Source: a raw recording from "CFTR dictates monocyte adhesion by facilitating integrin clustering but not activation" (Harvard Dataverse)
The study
The authors ask how the chloride channel CFTR, mutated in cystic fibrosis, affects monocyte adhesion and the integrins involved. Flow-chamber recordings were made on three days, with or without the chemokine CCL2 and with 0, 10 or 50 µM CFTR inhibitor.

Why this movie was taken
It is one field of the CCL2, 10 µM inhibitor condition, 15 September 2022. 'Rolling' names the assay, not what each cell does. The paper describes a chamber coated with P-selectin and ICAM-1. Monocyte source (possibly human blood), inhibitor compound and timing, shear stress and time since flow began are not recorded; no addition during filming is recorded. Greyscale is transmitted light with DIC-like relief; nothing is fluorescent, so integrins cannot be seen. Flow is right to left (inferred from motion). Dark bands at top or bottom appear to be channel walls. About 0.97 µm per pixel (inferred); 200 frames 0.3 s apart, 0 to 59.7 s, every third raw frame, without registration or shading correction. Cell density differs between fields.

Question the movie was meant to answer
How do monocytes given CCL2 and 10 µM CFTR inhibitor move, roll or stay attached under flow, compared with the other conditions?

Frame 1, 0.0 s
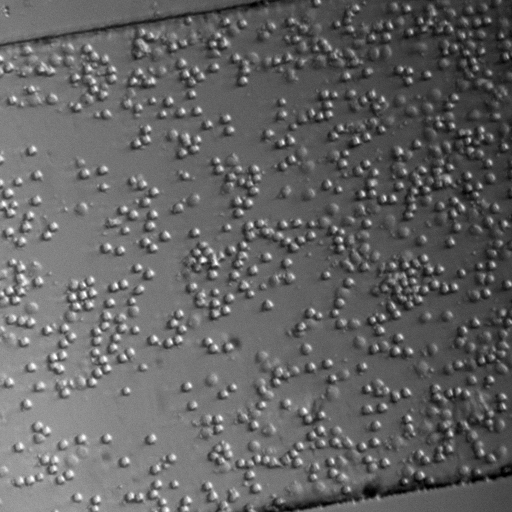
Monocytes have settled on a floor that imitates inflamed endothelium, with P-selectin to catch them and ICAM-1 to hold them. In leukocytes generally, PSGL-1 on the cell forms short-lived bonds with P-selectin that slow it into rolling. CCL2 then signals through CCR2, and inside-out signalling can extend β2 integrins such as LFA-1 and Mac-1, and α4β1, though ICAM-1 here serves mainly the β2 integrins. Firm arrest follows when integrin bonds outlast the drag of flow. The experiment asks whether blocking CFTR with 10 µM inhibitor changes that balance, whether by altering chloride balance, membrane potential or integrin signalling; the frame cannot tell these apart.

Hundreds of cells already lie near the floor, so accumulation began before filming. Most are round and compact with strong relief, as expected of rolling or newly arrested monocytes that have not spread. A minority are broader and fainter, perhaps flattened, damaged or slightly out of focus. Cells are denser upstream, and many sit in clumps and strings; attached leukocytes can capture others, but cell aggregation or uneven coating would also fit. One still frame cannot separate rolling from arrest, and without the other conditions it says nothing about the inhibitor's effect.

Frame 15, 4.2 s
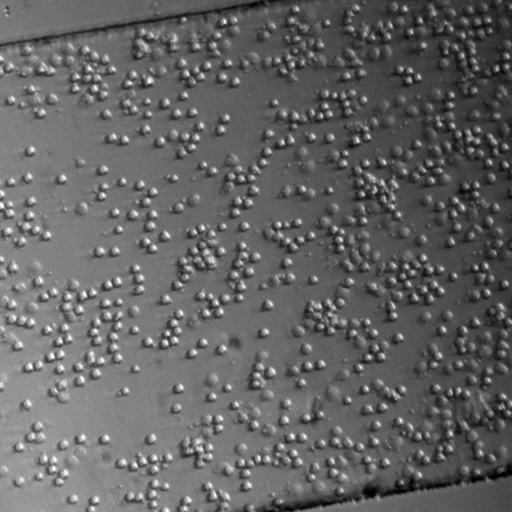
The monocytes are in three states: about half of the round cells hold still, roughly a fifth creep downstream, and clumps travel faster. The holders shift by less than 2 µm in 4.2 s, so their bonds currently outlast the drag, though four seconds cannot prove stable arrest. The creeping cells move at a median near 2 µm/s, the fastest by about 25–30 µm, as expected for slow rolling, in which P-selectin bonds probably break at the rear as new ones form in front; in neutrophils on P-selectin, each broken rear tether lets the cell jump forward (PMC4928115).

The dense mid-channel clump covers about 65–85 µm, changing shape and leaving cells in its wake. Its raised cells probably catch more drag while fewer touch the coating. Another clump moves faster still along the lower wall.

Most pale, broad cells stay put, which makes attached, flattened or damaged cells likelier than drifting ones. One small clump slows as it reaches two of them and then nearly stalls, by sticking to them or by simple obstruction. The clumps are thus partly mobile aggregates, not just local capture. What the inhibitor contributes remains unknown.

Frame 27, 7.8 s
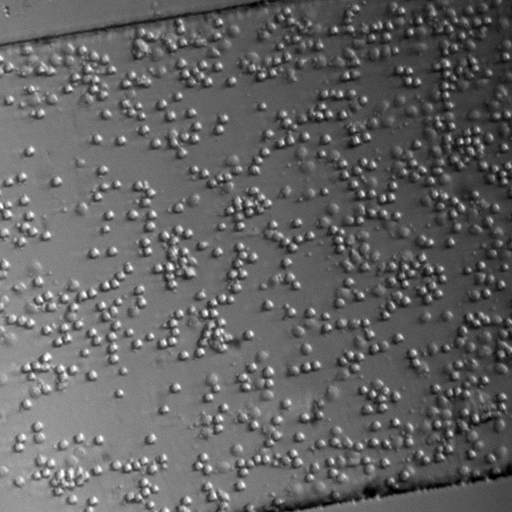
The clumps now move in stop-and-go steps while most single monocytes beneath them hold or creep. One clump stays almost in place for over a second, then breaks loose and moves roughly 60 µm within 0.6 s before slowing. Such a jump suggests that a few shared attachments, to the coating or to neighbours, failed together. Monocytes remain along its former path, shed from it or previously hidden beneath it.

A second clump tumbles about 115 µm downstream, reshaping as it goes, and slows sharply on meeting a string of slower cells. The clump near the lower wall likewise sweeps forward, then stops among resident monocytes. Together with the earlier stall, this strengthens the case that attached cells slow or catch moving aggregates, by adhesion or obstruction.

About half of the round monocytes shift by less than 2 µm over these 3.6 s, and roughly a fifth creep at more than 1 µm/s, mostly about 1–5 µm/s, so clump speed would misrepresent single-cell behaviour. Chance contacts and shear explain these stops and starts without any change in integrin activation.

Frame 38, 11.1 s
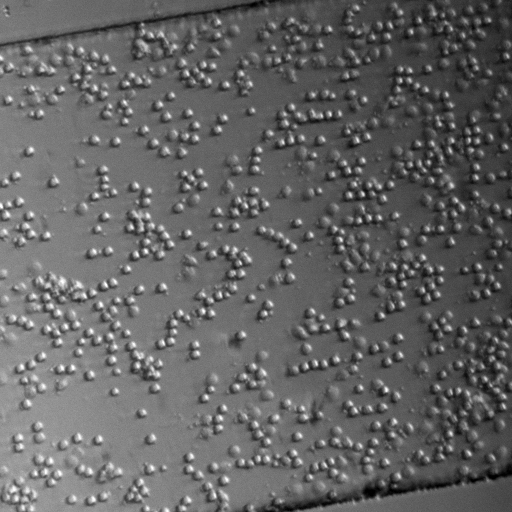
The mid-channel clump partly peels apart, showing that its cell–cell and cell–floor attachments differ in strength. For about 2 s it barely advances, then its lower part lifts off and travels roughly 80 µm in 0.6 s, mostly within one 0.3 s step, going blurred as it probably leaves the focal plane. It slows abruptly and stretches out among resident monocytes. A few pale, broad cells stay behind where it hung, so they may have been its anchor. A fast aggregate from upstream then joins the cells left above.

A neighbouring clump hardly advances until about 9 s, then tumbles roughly 60 µm by 11.1 s, packing tighter and leaving monocytes in its wake. Its hold was therefore as temporary as the first clump's. The clump near the lower wall has also restarted, so its earlier stop was not lasting arrest.

About half of the round monocytes outside the clumps still hold, and others creep a few µm per second, as before. Selectin tethers for the creepers and longer-lived bonds for the holders would fit this, but integrin state is unseen, and an effect of CFTR inhibition cannot be inferred from this field alone.

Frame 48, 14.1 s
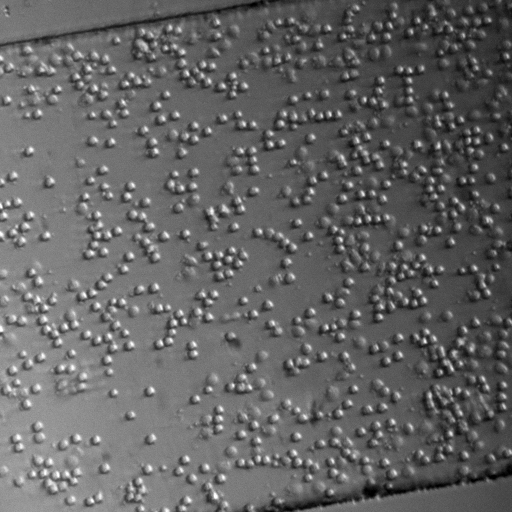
The aggregates are now coming apart, probably because drag pulls hardest on raised cells with little or no contact with the coating. The downstream clump loses its upper layer first: raised monocytes slide away by about 13 s, while cells beneath them hold or creep. This supports the earlier idea that some monocytes in a clump's wake had been hidden under it.

Another clump barely moves for about 1 s, advances roughly 25–30 µm within 0.6 s, then pauses and piles up tightly. By 14.1 s it is streaking downstream, so the pause was again temporary. A third clump splits: one part lags as a loose string, while the other runs into a slow doublet and stays there, by adhesion or obstruction. The long curved string also breaks, its upstream part gathering into a compact cluster.

About half of the round monocytes still hold within 2 µm and roughly a fifth creep at more than 1 µm/s, so single-cell adhesion shows no clear change.

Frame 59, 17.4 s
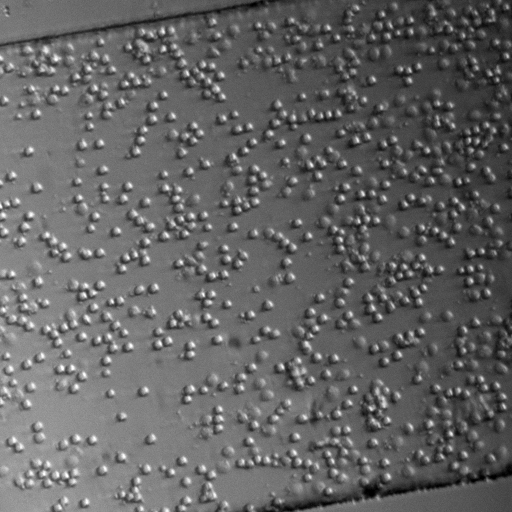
Adhesion differs even between neighbouring monocytes. In the mid-channel arc, five cells shift by less than about 1 µm in 3.3 s, while the arc's downstream tip creeps about 4 µm. Drag there should be similar, so bond number, bond type or local coating probably differs. Integrin–ICAM-1 arrest would fit the holders, but long-lived selectin tethers are not excluded.

The aggregates keep splitting by this same imbalance. One advances slowly until about 16.2 s, then its compact part breaks away, goes roughly 75–90 µm in 0.6 s with cells blurring, and slows among residents; a string of slower monocytes stays behind. A smaller group also peels from an upstream cluster and runs about 65 µm in 1.2 s. A third aggregate surges, then slows sharply from about 15.6 s, still compact; the pale cells it left upstream have not followed, so they are attached independently of it.

The aggregate streaking at 14.1 s has left the field. The inhibitor's contribution still cannot be judged.

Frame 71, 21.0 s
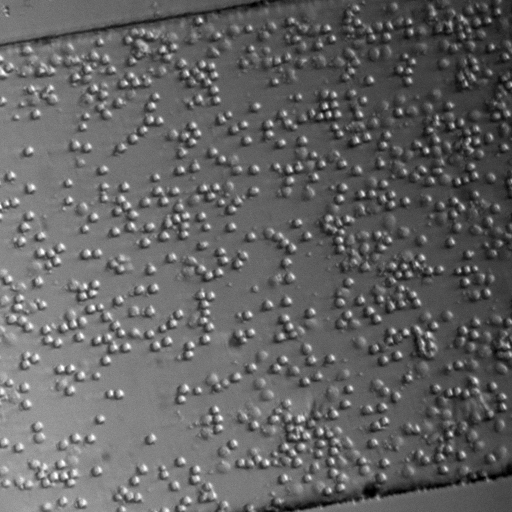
The aggregates keep swapping cells with the floor, while firmly attached monocytes stay independent of them. The compact aggregate nearer the lower wall barely moves until about 18 s, then loosens, travels roughly 65–75 µm, leaves doublets behind and merges with slower monocytes into a broad cluster. Drag probably broke its few anchors, and resident cells then slowed it by adhesion or obstruction. The aggregate downstream of it instead speeds up, blurs at about 20.4 s and disappears from that stretch, so not every encounter captures. A new one arrives from upstream, tumbling at roughly 30 µm/s with little slowing.

Individual adhesion still varies. The mid-channel arc's holders have now stayed within about 1 µm for about 7 s, strengthening the case for arrest without proving integrin bonds. In a string further downstream, the leading monocyte creeps about 15–20 µm while others shift less, stretching the string. Nothing here isolates the inhibitor's effect.

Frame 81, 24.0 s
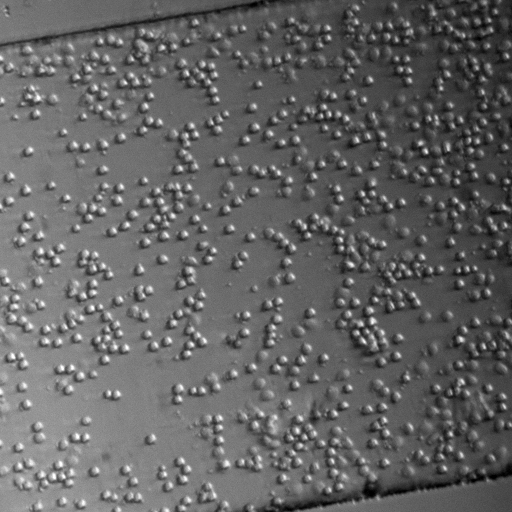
Cell–cell attachments are now visibly shared between anchored and moving monocytes. In the mid-channel cluster, the upstream part barely shifts while its leading cells advance about 30 µm and draw out into a chain that stays joined to it. This fits downstream cells rolling faster than anchored neighbours release them, although separate cells rolling in file would look similar.

The aggregate that was tumbling in at about 30 µm/s drops to roughly 10–20 µm/s as it runs into resident monocytes, then moves about 20–25 µm in the last 0.6 s. New contacts, adhesive or obstructive, braked it only briefly. Nearer the lower wall, the broad merged cluster holds until a raised, blurred group separates from its downstream side by 24.0 s; this group was probably less anchored than the cells left behind.

The mid-channel arc's holders have still hardly moved after about 10 s, further favouring arrest over slow rolling. The inhibitor's part in this remains untested here.

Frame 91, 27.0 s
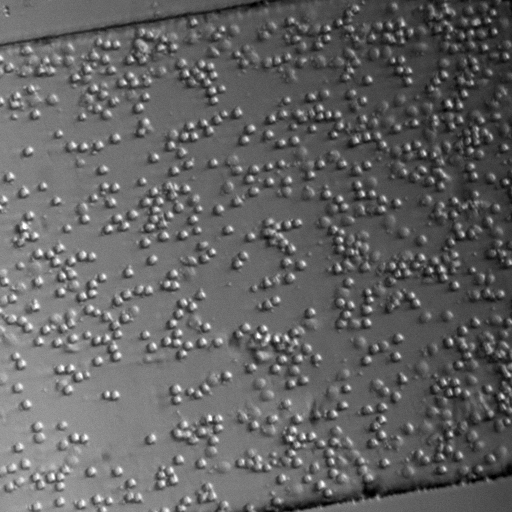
The monocyte aggregates are moving by progressive unbinding, then rapid release. The compact aggregate below mid-channel first loosens into a chain and advances roughly 40 µm over 2.4 s. It then travels about 55–60 µm in the last 0.6 s, ending packed among resident cells. Drag probably peeled or rotated its cells until the last attachments gave way; many upstream monocytes stayed behind, so they were held separately.

The mid-channel arc now receives a small group of monocytes that releases after about 26 s and slows on reaching it. Its nearest cells shift only a few µm, so contact has not dislodged them. This favours firm arrest, perhaps through integrins, over weak tethering, though the force of the contact is unknown.

Nearer the lower wall, the raised group advances in steps and gathers around a resident string, by adhesion or obstruction. A doublet downstream and several pale, broad cells remain in place, so release is still local. The inhibitor's role is unresolved.

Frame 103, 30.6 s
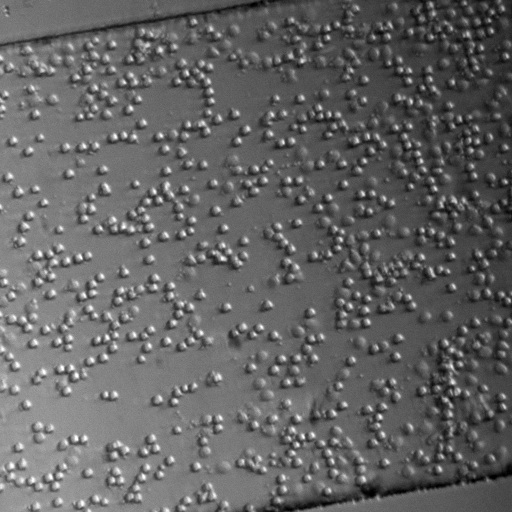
The compact aggregate below mid-channel detaches completely, showing that capture by resident monocytes can be temporary. It creeps only about 20–25 µm until 28.2 s, packing tighter, then its last anchors probably fail together: it travels roughly 110 µm in 0.6 s, most of it in one 0.3 s step, blurring. It slows only briefly at about 29.4 s before moving past attached cells, and has left by 30.6 s. Monocytes and pale, broad cells it passed over remain, so they were held independently.

The small group that reached the mid-channel arc also releases, moves about 40 µm and gathers at a nearly stationary doublet. Much of the arc's upper part still holds, strengthening the case for arrest there. Upstream, round monocytes slip off a patch of pale cells that stay put, more as expected of a fixed obstacle or weak anchor than a partner in rolling.

Near the upstream edge, arriving monocytes pile into a column across the flow, slowed by residents through adhesion or obstruction. This adhesive variety cannot be assigned to the inhibitor.

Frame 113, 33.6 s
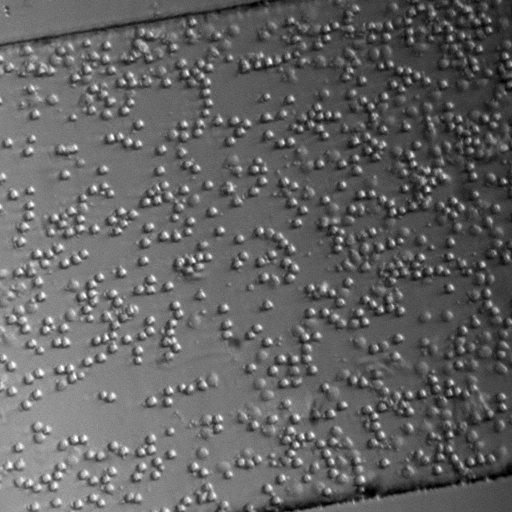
The monocyte column near the upstream edge collapses, showing that slowing by residents had not anchored most of it. Between 30.6 and 32.1 s its upper part folds over and advances roughly 50 µm, then nearly stalls for about 0.9 s. By 33.6 s the raised cells are streaking away, leaving a short row of monocytes behind. Drag probably packs these cells against residents until the remaining contacts fail together. A triplet of monocytes and two pale cells close to its path stay within a few µm, so they were held independently.

Mid-channel, a small group slips off the patch of pale cells and runs about 40 µm in 1.5 s, while the patch again stays put, supporting weak attachment or simple obstruction there. In a curved string downstream of it, some cells swing forward roughly 10–30 µm as others barely move, another sign of unequal anchoring between neighbours. The inhibitor's contribution stays unresolved.

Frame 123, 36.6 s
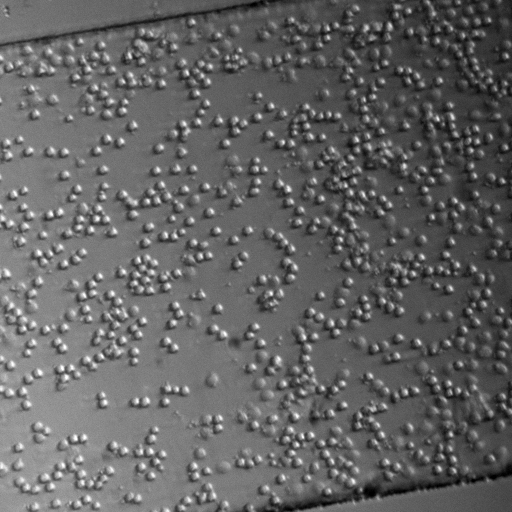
Upstream of the arc, two monocyte aggregates release in sequence and then pile up behind residents, rebuilding the kind of column that collapsed near the lower wall. The leading aggregate barely moves until 34.5 s, then splits and draws out. Its front runs roughly 60–65 µm in 1.2 s, then nearly stalls where resident monocytes are dense. A second aggregate follows and closes in behind it, leaving a ragged column across the flow by 36.6 s. Crowding probably adds contacts and shelters cells behind the front, so the slowing need not mean stronger integrin adhesion.

A small group travels about 55 µm and slows at the arc's lower end. The arc's main holders still shift only a few µm, favouring firm arrest, but its downstream tip cell creeps about 11 µm and separates, so even this string is unequally anchored. Downstream of the arc, a compact cluster advances roughly 40 µm by about 35 s, then almost stops, leaving several monocytes behind. The inhibitor's effect is still untested.

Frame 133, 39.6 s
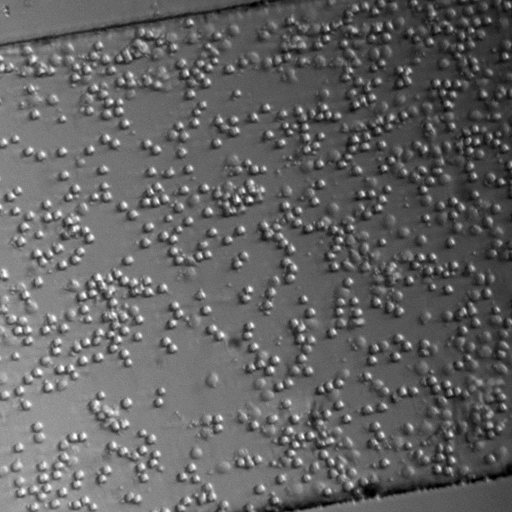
The rebuilt column upstream of the arc fails unevenly, so its crowding gave only temporary resistance. Its upper part folds forward, then travels roughly 70–75 µm between about 37.2 and 38.1 s, blurring as cells probably lift away from the coating. By 38.7 s a compact aggregate has gathered among resident and pale cells, where it advances much more slowly, braked by adhesion or obstruction. The column's lower part mostly creeps, so its cells are probably better anchored or more sheltered.

The arc gains monocytes at its upper end while its main holders still shift only a few µm, further favouring firm arrest. The group at its lower end loosens instead, and some cells move ahead.

Nearer the lower wall, a raised group runs about 110 µm within 0.3 s after 38.7 s, far too fast for rolling, and slows among resident doublets. At least one doublet in a row there holds while its neighbours are gone, perhaps carried along. Local anchoring explains this range; the inhibitor's share remains unknown.

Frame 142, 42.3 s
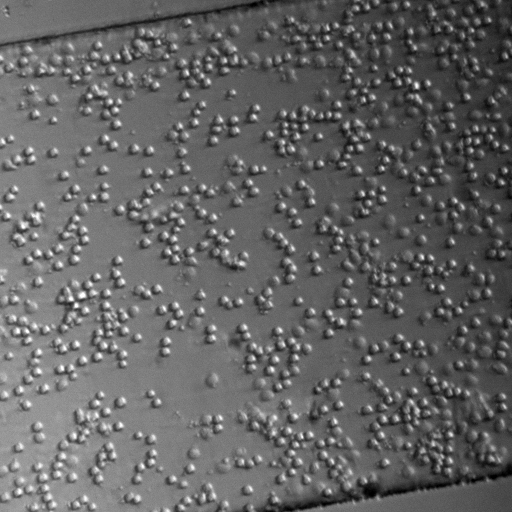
The monocytes that recently joined the mid-channel arc prove only temporarily attached, while its older holders resist the same flow. From about 40.8 s, cells at the arc's upper end swing downstream into a row. By 42.0 s they have broken away as a raised, blurred group, and by 42.3 s they gather beside a nearly stationary doublet. The cells lower in the arc mostly shift only a few µm, favouring firm arrest, perhaps through integrin bonds. Newcomers held mainly through neighbours would probably have had fewer contacts with the coating.

The compact aggregate downstream of the arc hardly moves until 40.2 s, then advances roughly 35–40 µm in 0.6 s and slows among residents. By 42.3 s it has loosened and some cells are streaking, so this braking too was brief. In the next cluster downstream, the front creeps about 20 µm while a rough-textured patch largely holds.

Near the lower wall, another raised group releases around 40.5 s and regathers among residents. The inhibitor's contribution remains unresolved.

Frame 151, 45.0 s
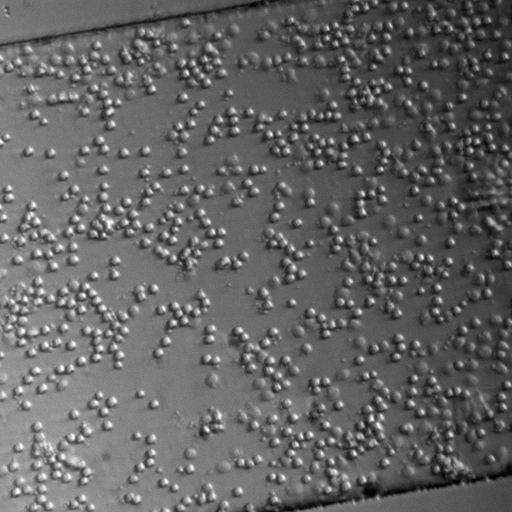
The monocytes keep alternating between release and braking, and which cells move depends on their own anchoring more than on their neighbours'. In the cluster downstream of the arc, raised front cells slide about 25–30 µm by 43.8 s, then slow and loosen among residents. The rough-textured patch just upstream holds through this and through new arrivals, so its attachment is independent of theirs.

The aggregate that was streaking at 42.3 s moves about 25 µm in 0.3 s, then only about 20 µm more by 45.0 s, braked again by adhesion or obstruction. Closer to the upper wall, a compact group likewise advances by about 43.8 s and nearly stalls. The arc's main holders still shift only a few µm, while upstream neighbours appear to creep about 15 µm and join it, consistent with arrested cells slowing rolling ones.

Near the lower wall, a raised group sweeps downstream and regathers as a slanted band. A blurred aggregate enters from upstream at 45.0 s. None of this isolates the inhibitor's effect.

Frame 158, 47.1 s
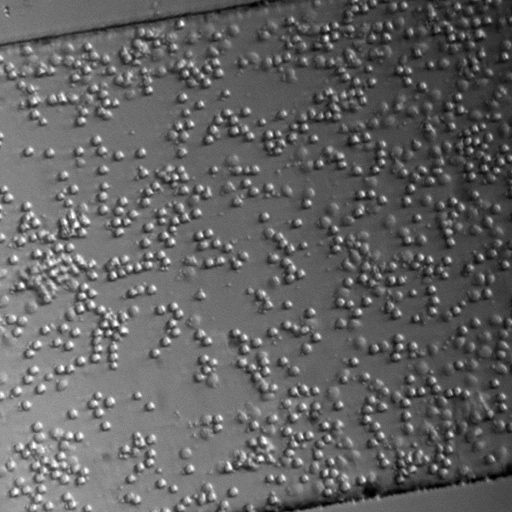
The monocyte aggregate that entered at 45.0 s shows the extremes of attachment within one run. It covers about 340 µm by 46.2 s, averaging roughly 0.3 mm/s and reaching about 0.5 mm/s in its last step, as a blur. That is far above the creep of single cells, so it was probably carried raised in the flow with few bonds. It then slows several-fold among residents and packs tightly by 46.5 s, surges about 60 µm in 0.3 s, and is compact again by 47.1 s. A row of monocytes stays behind; they may be shed cells, residents or both.

Some small groups in its way are gone, perhaps swept along, but a pale cell and a branched string beside its path shift only a few µm. Fast passage therefore does not generally dislodge anchored neighbours.

Other aggregates step independently: one downstream advances about 25 µm by 46.2 s, then nearly stops, while the slanted band near the lower wall runs about 110 µm and regathers. The inhibitor's part remains untested.

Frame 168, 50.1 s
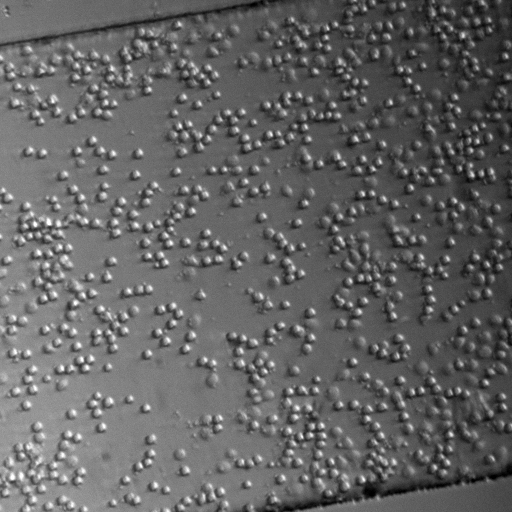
Monocytes trailing the big aggregate prove weakly held too. The aggregate itself escapes downstream by 47.7 s, so its tight packing was another brief hold. The row in its wake draws together, advances roughly 55–60 µm by 48.6 s, then nearly stalls against residents until about 49.5 s and loosens. Few lasting bonds to the coating would explain this.

A small group nearer the lower wall reshapes in place, then advances about 80 µm by 48.9 s and runs into residents. In contrast, a compact cluster beside the aggregate's path spreads out among residents, perhaps because more of its cells touch the coating.

Near the lower wall, a raised group covers about 50–60 µm in 0.3 s, stalls, then passes a curved string by 50.1 s. Part of that string is lost, but several cells shift only a few µm. A short row below the trailing cells creeps at about 1–2 µm/s, and a mid-channel string upstream holds. Slow rolling and probable arrest therefore persist beside aggregate transport; the inhibitor's contribution stays untested.

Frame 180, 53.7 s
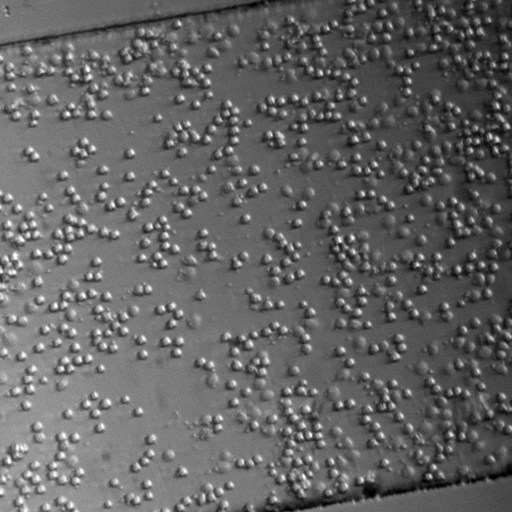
Slow rolling now builds small clusters, because free monocytes catch up with held ones. Near the downstream edge, spaced cells creep about 10–20 µm and pack by about 51.9 s around a nearly stationary round cell and a pale one. Nearby, a doublet closes as its rear cell advances and its front cell holds. Different creep speeds can therefore produce clumps without stronger integrin activation, although cell–cell adhesion may keep them together.

Another string shows the reverse, a weakly held end. Cells at its upstream end release after 52.5 s, blur as they slide along it, and by 53.7 s bunch at its downstream end. Several string cells barely shift, so they probably served as anchors or obstacles.

Near the lower wall, a raised aggregate runs at about 51.9 s, then slows among residents; the remaining curved-string cells further downstream hold within a few µm, favouring arrest. The inhibitor's effect remains untested.

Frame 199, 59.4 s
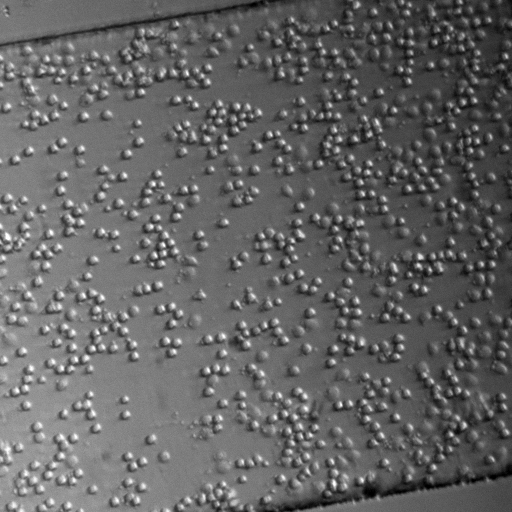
The monocytes keep exchanging between moving aggregates and held groups to the end of the filmed minute. Mid-channel, a row of free cells stretches upstream from a slowly creeping string, then closes up behind it by 58.5 s into a compact cluster. Its downstream cells shift only a few µm and so act as a brake, which again builds a clump without requiring stronger integrin activation.

Further upstream, a compact group slips off a patch of pale cells after 54.6 s and spreads into a loose row; the patch stays, independently anchored. A large upstream aggregate reshapes from about 56.4 s, slants and splits: its front advances roughly 90–100 µm by 59.4 s while other cells lag among residents, as unequal anchoring predicts.

Several small groups downstream barely move over 5.7 s, favouring arrest, while nearby free monocytes creep at up to about 4 µm/s. Rolling, holding and aggregate transport thus coexist throughout; only comparison with the other conditions could reveal CFTR's share.

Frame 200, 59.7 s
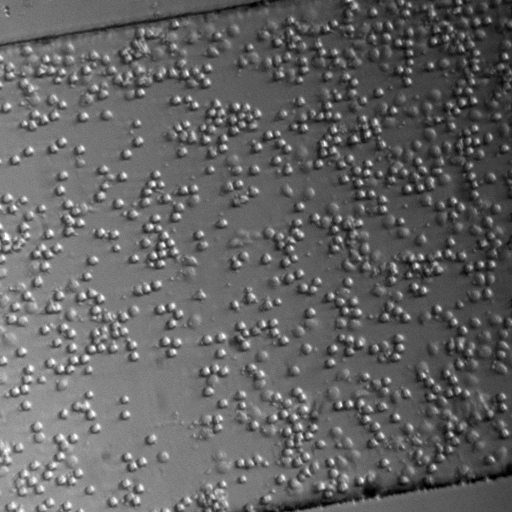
A few monocytes at the downstream edge of a mid-channel cluster let go, so the last frame still shows adhesion failing cell by cell rather than across the cluster. About three or four cells that were in place at 59.4 s are gone, and a faint smear lies roughly 20–25 µm downstream. That is about 65–80 µm/s, far faster than rolling, so they probably lifted into quicker flow with few or no bonds to the coating.

The monocytes they had been touching, and a single cell just beside them, do not measurably move, so these have their own anchors. Whether those anchors are integrin or selectin bonds cannot be seen.

Most other monocytes look unchanged, but slow rolling would cover only about 1 µm in 0.3 s, so this interval cannot separate rolling from arrest. The minute ends with creep, holding and aggregate transport side by side, and CFTR's share still requires the other conditions.

